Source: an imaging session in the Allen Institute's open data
# Each picture sets its own level of activity in the inhibitory cells of visual cortex

A head-fixed mouse runs on a disc while a photograph flashes in front of it, over and over. Between flashes the screen is always the same grey. Yet in this mouse, the inhibitory neurons of primary visual cortex did not return to a common level in those grey gaps. Between flashes of one photograph their calcium indicator glowed about 15% brighter than between flashes of another. In this slow signal, the flashes themselves were small ripples on top.

While the mouse ran, the picture mattered more to this level than speed did, though stopping altogether had just as large an effect. The picture also shaped how far cells climbed when a flash was left out. All this happened in an animal that mostly failed its task: it often noticed when the picture changed, answered too late, and then largely gave up.

## The circuit and the experiment

Inhibitory neurons control when and how strongly the excitatory cells of cortex fire. Other work divides them into a few families. Parvalbumin (PV) cells inhibit cell bodies and follow the activity of their neighbours. Somatostatin (SST) cells inhibit dendrites. VIP cells, concentrated in the upper layers, mainly inhibit SST cells and are inhibited by them in return. Layer 1 holds further types that provide slow, diffuse inhibition.

In this five-month-old female mouse from the Allen Institute, inhibitory cells of all families carried the calcium indicator jGCaMP8s. The session followed 559 of them in a column 400 µm wide, at eight depths from 42 to 324 µm, about 9.5 times a second. Their families are unknown. Signals are given as percent fluorescence above each cell's baseline (ΔF/F), and differences as points on that scale. The baseline is not silence, so twice the signal does not mean twice the firing.

For an hour, one of eight natural pictures appeared for 0.25 s every 0.75 s. After a variable number of repeats the picture changed, and a lick 0.15–0.75 s later earned water. Licking too early postponed the change. About 4% of flashes were omitted. Five minutes of grey screen came before and after the task, and a repeated film ended the session. This stage of the protocol follows training, so the pictures should have been familiar. Here they are named A to H, from the highest level of activity to the lowest.

## 1. Most inhibitory cells agree on which pictures are strong

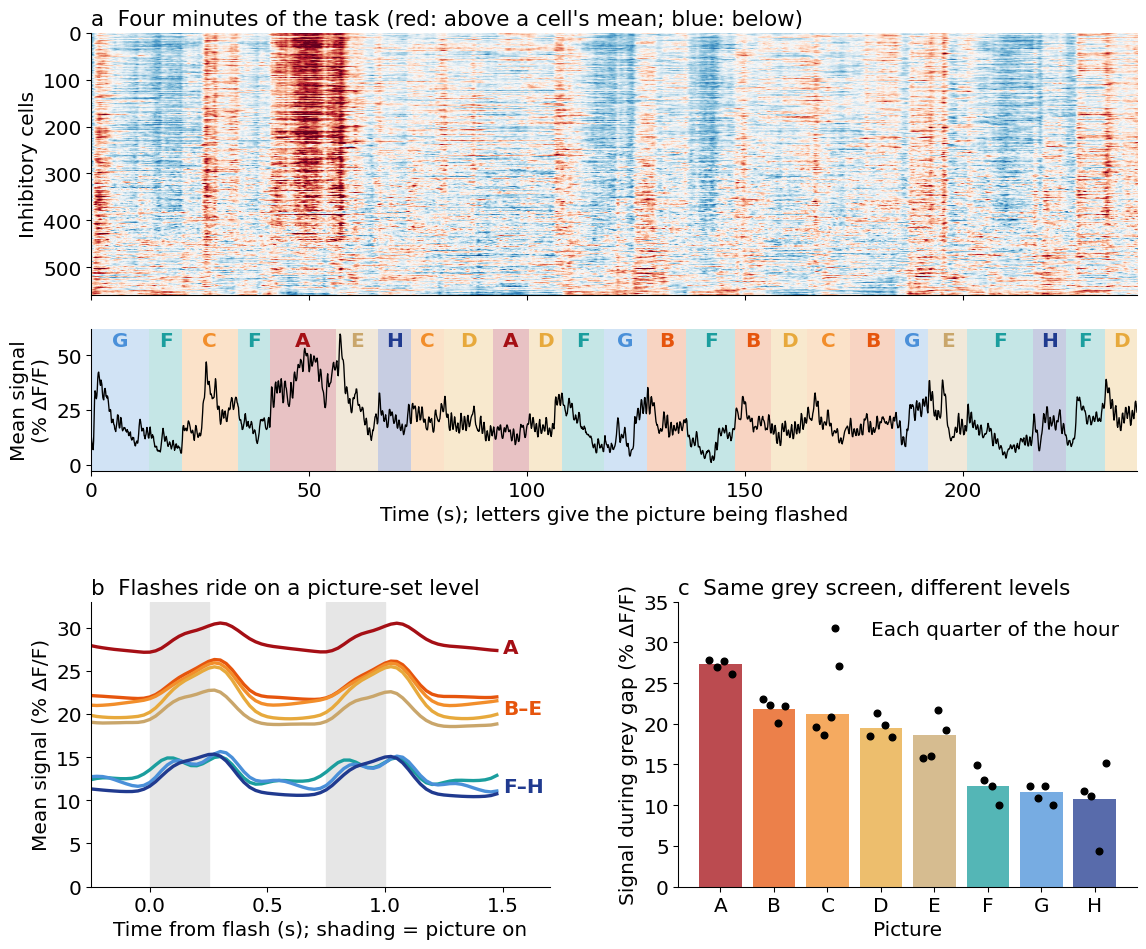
Once a picture had been repeated a few times, the population's signal late in the grey gap averaged 27% for picture A, 19–22% for B to E, and 11–12% for F to H (panels b and c). Single spells of one picture varied widely, from 13% to 39% for A (panel a shows a strong one and a weak one). Each flash added a bump of only 2–5 points. In the median cell, the best and worst pictures lay 22 points apart, while the ripple of the flash cycle measured 4.6.

The level depended on the picture in 555 of the 559 cells, and the cells largely shared their preferences. Picture A gave the highest level in 54% of them. In all, 431 cells were reliably more active with A than with F to H, and only 57 showed the reverse. These dissenters were commonest at the deepest level, where they made up 21% of cells.

Running does not explain the difference. At speeds of 10–20 cm/s, A still gave 29% and F to H gave 12–14%. On held-out stretches of the session, the picture predicted 32% of the variance in the population's gap signal. Running speed predicted 5%, in a mouse that rarely stopped. The gulf between A and F to H appeared in every quarter of the hour. The surrounding mesh of inhibitory axons and dendrites, the neuropil, showed the same ordering. The cell bodies kept it after all of that background was subtracted, though the gulf narrowed from 16 points to 11 and A remained the favourite of only 38% of cells.

The likely cause is shared input. Inhibitory cells are known to pool many nearby excitatory cells, and this column sees only one patch of the screen. Pictures matched in overall brightness can differ greatly in the contrast and brightness of that patch. This remains a guess, because the pictures were not available for inspection. It predicts that a column looking elsewhere would rank them differently.

## 2. The trace of a picture builds and fades over about two seconds

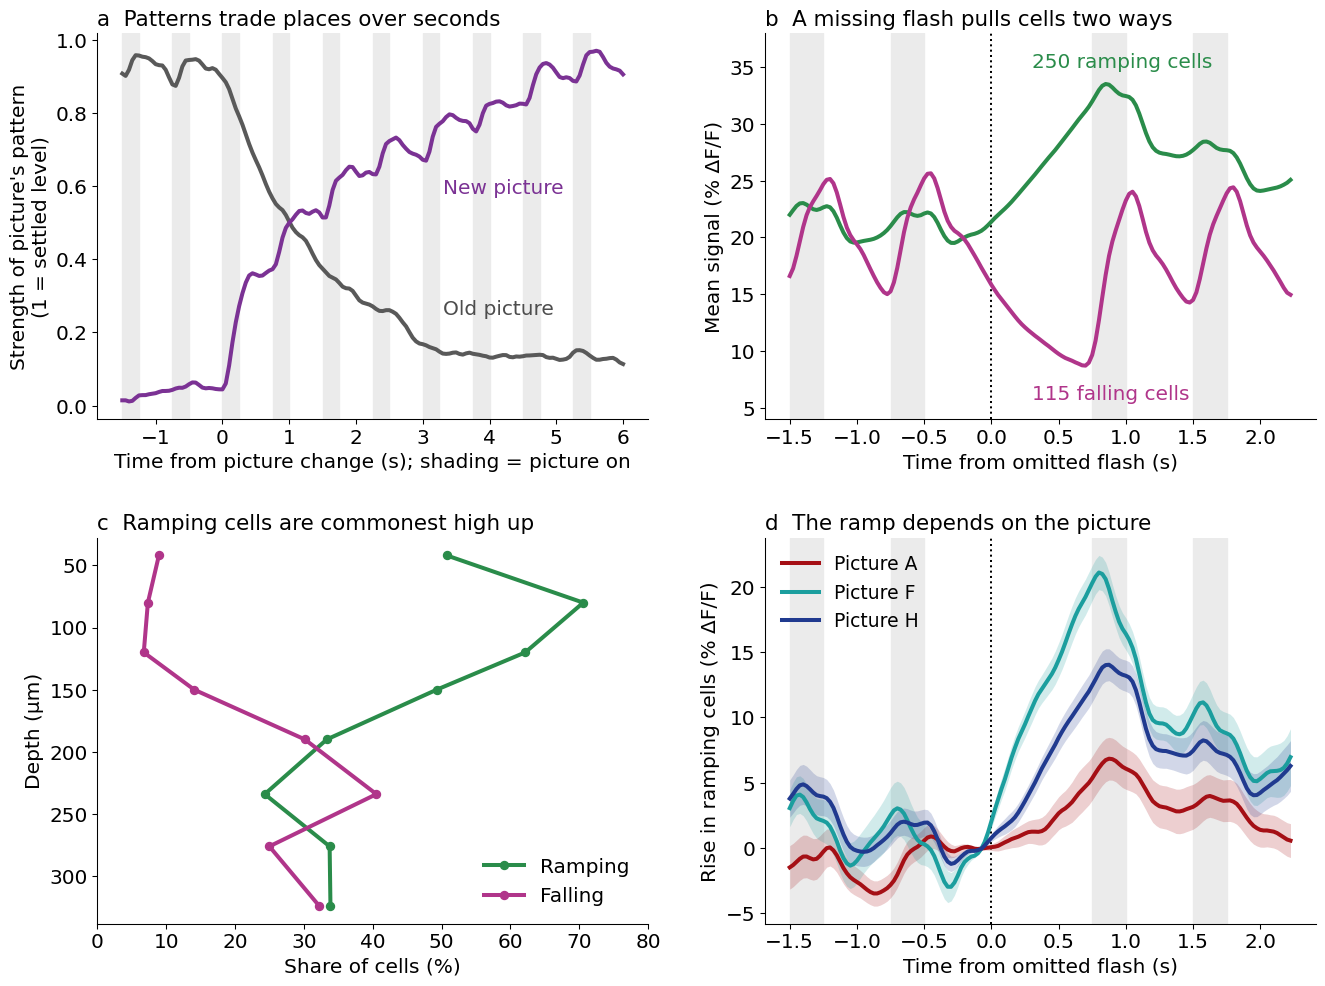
Beyond the shared level, each picture left its own pattern across cells. The pattern in a single grey gap identified the picture on 99.6% of held-out repeats, where chance is 12.5%. It still did so 92% of the time at the end of an omission, more than a second after anything had been shown.

The pattern was slow to change (panel a). In the first gap after a switch, the cells carried 61% of the old picture's pattern and only 36% of the new one. The new pattern then climbed flash by flash, with a time constant of 1.8 s.

This looks like a memory of the kind the task requires, but two results argue against cells actively holding it. First, the pattern leaked. Across one omitted flash it fell to 70% of its strength (95% interval 61–78%), about what passive decay with the same time constant predicts. Second, it lasted longer in cell bodies than in the neuropil. Cell bodies kept 59% of the population's picture-dependent level through an omission, and the neuropil kept 32%. Thin processes clear calcium faster than cell bodies do, so lingering calcium could produce this difference.

The level was only partly the piled-up tail of the brief flash response, however. A cell's ranking of pictures by level matched its ranking by bump size weakly (median correlation 0.24), and its ranking by response to a picture's first flash moderately (0.47). Picture D gave the largest bump and only a middling level.

The most economical reading is that pictures change firing both during and shortly after each flash, and that calcium sums those changes over seconds. The session does not establish persistent firing. Spikes recorded from visual cortex in the same task identify the picture poorly during an omission (Nitzan and Buzsáki, 2025, Science Advances). Earlier work on this task favoured depressed synapses over sustained activity as the store for the previous picture (Hu et al., 2021, PLoS Computational Biology).

## 3. Upper cells climb when a flash is missing, and many deeper cells sink

Across 185 omissions, 250 cells (45%) ramped upward, by 9.7 points on average. Another 115 (21%) fell, by 9.1 points (panel b above). These groups are the two ends of a continuum, but each cell kept its place on it: responses to odd and even omissions correlated at 0.94 across cells.

Depth partly sorted the two behaviours (panel c). At 80–120 µm, 66% of cells ramped and 7% fell. From 190 µm down, 31% ramped and 32% fell. The falling cells were the more conventionally visual. They rose by 7.0 points with each repeated flash, against 1.5 for ramping cells, and they followed the film more reliably (median correlation between showings 0.54 against 0.32).

Identified VIP cells are known to ramp between familiar pictures and through omissions (Garrett et al., 2020, eLife). The ramping cells here probably include many of them, while the falling cells probably include PV and SST cells that have lost their visual drive. But ramping cells made up nearly half the sample, and 51% of the cells at 42 µm, within layer 1 (44% with all neuropil subtracted). Ramping is therefore unlikely to belong to VIP cells alone.

## 4. The omission ramp depends on which picture came before

A pure signal that an expected event had failed to occur should be similar for every picture. This one varied more than fourfold (panel d above). Ramping cells rose by 18 points when F was omitted (17 omissions) and by only 4 when A was omitted (28 omissions). The picture accounted for 26% of the variance between omissions, far more than chance.

Room to rise was part of the reason. After pictures A to F the cells all climbed to much the same height, 32–37%, so the small ramp after A largely reflects a high start. But G and H left the cells lower than F did, yet gave ramps of only 10–11 points, which ended near 24%.

The ramp also began too early to be a reaction to the omission. The cells turned upward about 0.2 s after the last picture vanished, nearly 0.3 s before the next was due. Pictures followed by a steeper climb in ordinary gaps gave larger omission ramps (correlation 0.77 across the eight). Ramp size was unrelated to running speed. It was the same while the mouse worked for water as after it quit, at 9.9 and 9.6 points.

These cells behave as if each flash interrupts a climb that would otherwise continue. Spike recordings in the same task also show ramps that run through the omission without a break (Nitzan and Buzsáki, 2025). That study found no picture-specific omission responses among cells tuned to a single picture, so the dependence seen here needs confirming with spikes.

A plausible but untested mechanism is rebound from inhibition. VIP and SST cells oppose each other and prefer weak and strong contrast respectively (Millman et al., 2020, eLife). Picture F may recruit strong inhibition of the ramping cells, which then wears off. These cells also rose from 20% to 40% in the minute after the flashes ended for good, against 18% on the same grey screen just before the task. That happened only once, as the mouse slowed from 30 to 17 cm/s, so it is weak support for a rebound.

## 5. Moving lifts most cells, but running faster adds little

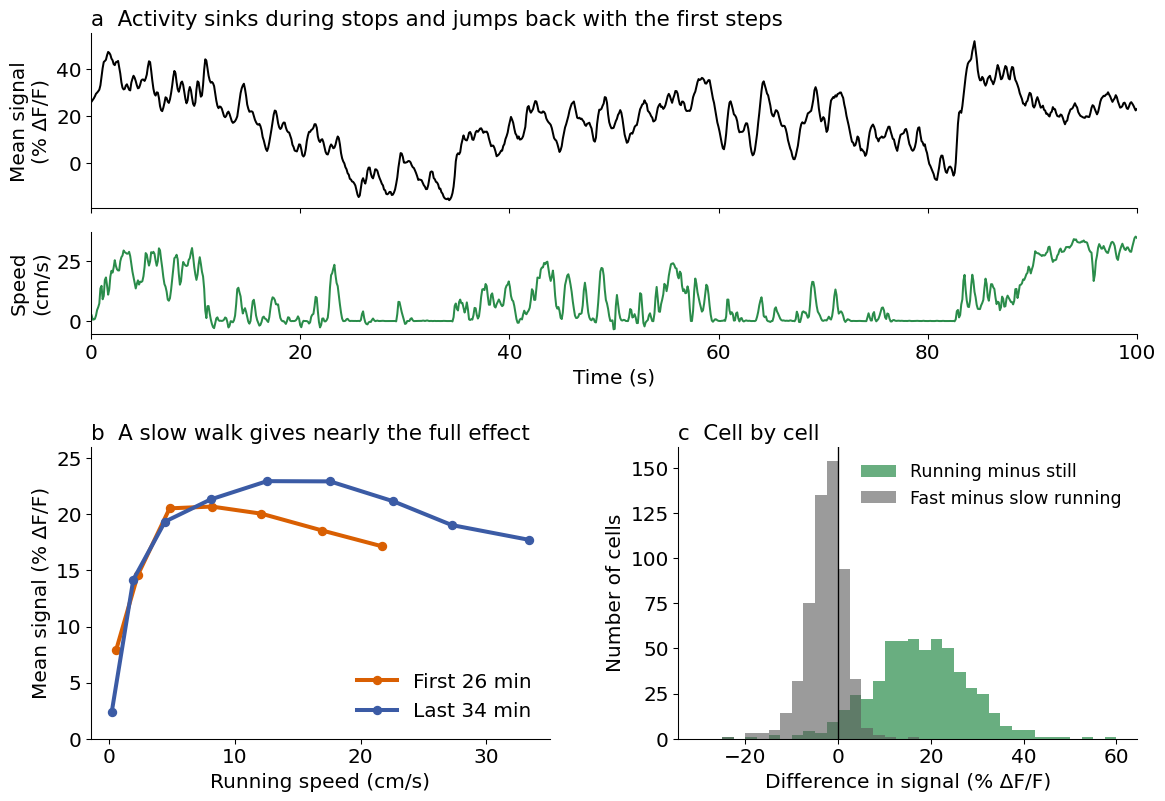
This mouse ran faster than 5 cm/s for 91% of the task. It stood still for only about a minute in total, in 27 stops, with four fifths of that time falling in one ten-minute stretch. In those stops the population's signal sank from 20% to 2% on average, a drop as large as the gulf between the strongest and weakest pictures. In the longest stops it reached about 15 points below baseline, and it jumped back with the first steps (panel a). Of the 559 cells, 475 (85%) were reliably more active during running, and only four during stillness. The bump evoked by each flash also shrank during stops, from 3.8 points to less than 2.

Ramping and falling cells, opposites during omissions, behaved alike here: 86% and 83% of them preferred running. Movement of the brain through the focal plane should brighten some cells and dim others, so it is a poor explanation for so one-sided an effect.

A walk of about 5 cm/s gave nearly the full rise (panel b). Beyond that, the relation flattened and then reversed slightly. Above 22 cm/s, 249 cells were less active than at 5–15 cm/s and 34 were more active, with a median drop of about 2 points (panel c). Nearly all such fast running came after the mouse had quit the task, but the reversal held within that period alone.

Running is known to raise the activity of VIP, SST and PV cells together during visual stimulation (Pakan et al., 2016, eLife). The step-like shape here suggests that the cells respond to being in an active state, perhaps through acetylcholine and stronger excitatory drive, and care little about speed itself.

Picture and running together still left 59% of the population's gap signal unexplained. That remainder waxed and waned over several seconds and was shared between upper and deeper cells (correlation 0.67). Arousal and shifts of gaze are the obvious candidates, but no pupil or eye record was available to test them.

## 6. The cells register changes whether or not the mouse answers

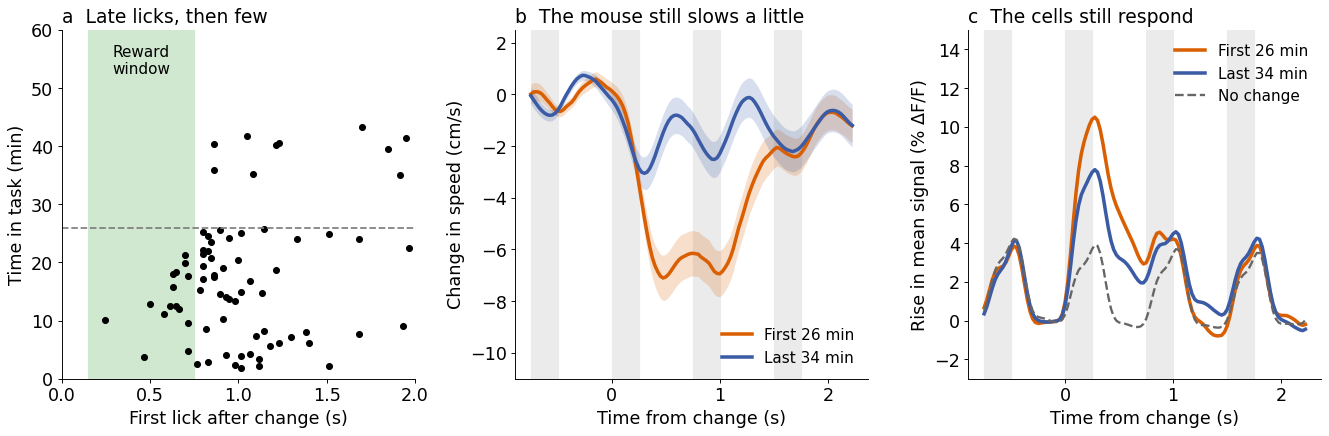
The mouse earned water on just 14 of 288 changes, a score that understates what it saw. In the first 26 minutes it licked within 1.5 s of 60 out of 90 changes (67%), compared with 32% of repeats that followed a similar pause in licking. But its licks clustered around a median of 0.88 s, just after the reward window closed (panel a). In the remaining 34 minutes it licked after only 6 of 198 changes. Even then, changes made it slow down by 1.8 cm/s, compared with 6.4 cm/s earlier, on top of a small dip in speed that came with every flash (panel b).

The inhibitory cells responded to changes throughout (panel c). A changed picture raised their signal by 7.8 points, against 3.3 for a repeat. A reliable excess appeared in 451 cells (81%), and in 54% with all neuropil subtracted. It was present at every depth and survived on trials where the mouse did not slow. While the mouse was working, it was about the same for changes it answered and changes it ignored (6.3 and 5.7 points, p = 0.56), though so few trials could hide a modest difference.

The response to a change did shrink, from 9.4 points early to 6.9 late, while the response to repeats held steady. The decline began before the mouse quit, so lost motivation cannot be separated from habituation. The simplest source for the excess is adaptation: a new picture arrives through synapses that the old one has not tired. The failure to earn water probably arose beyond this circuit, in the timing of the lick and later in the will to make it.

One link to behaviour is suggestive. Early on, the mouse licked after 30 of 33 changes to the three low-level pictures, F to H, but after only 30 of 57 changes to the others. It also licked more during repeats of F to H. With only eight pictures the relation between level and licking is uncertain (correlation −0.63, p = 0.09), and some feature of the pictures could drive both.

## 7. Cells that seem to ignore the flashes still follow the pictures

By the usual test, which compares activity just before and just after a flash, 472 cells were excited, 43 were suppressed and 44 (8%) showed no net response. The 44 were spread over all depths, and they were far from blind. In 43 of them the sustained level depended on the picture, with a median spread of 27 points. All 44 followed the film reliably, as did 550 cells overall.

No cell was indifferent to everything shown. About two thirds of the seemingly unresponsive cells were excited or suppressed by the flash of at least one picture, which an average over all eight hides. More than half were ramping cells, which tend to climb before the flash arrives. Slow calcium probably hides more, by carrying each flash into the baseline for the next. Truly silent cells may still exist, since dim cells are easily missed, and very weak responses could be borrowed from the neuropil.

## What this session can and cannot say

These results come from one column in one mouse on one day. The focus drifted by 8–15 µm over the session, enough to fail the Institute's quality check at six of the eight depths, which makes slow changes in single cells untrustworthy. The picture levels, the picture-dependent ramps and the change responses all held in the 267 cells with the steadiest brightness. Without an eye record, pictures might also act partly by changing gaze or pupil size.

Within those limits, three influences shaped this inhibitory population. Movement lifted most of it. The current picture raised or lowered it by about as much. Pauses between pictures tilted it toward the ramping cells of the upper layers. If calcium reflects inhibitory output, the excitatory cells nearby met each picture under a different amount and mix of inhibition, whether or not the mouse was trying to earn water.

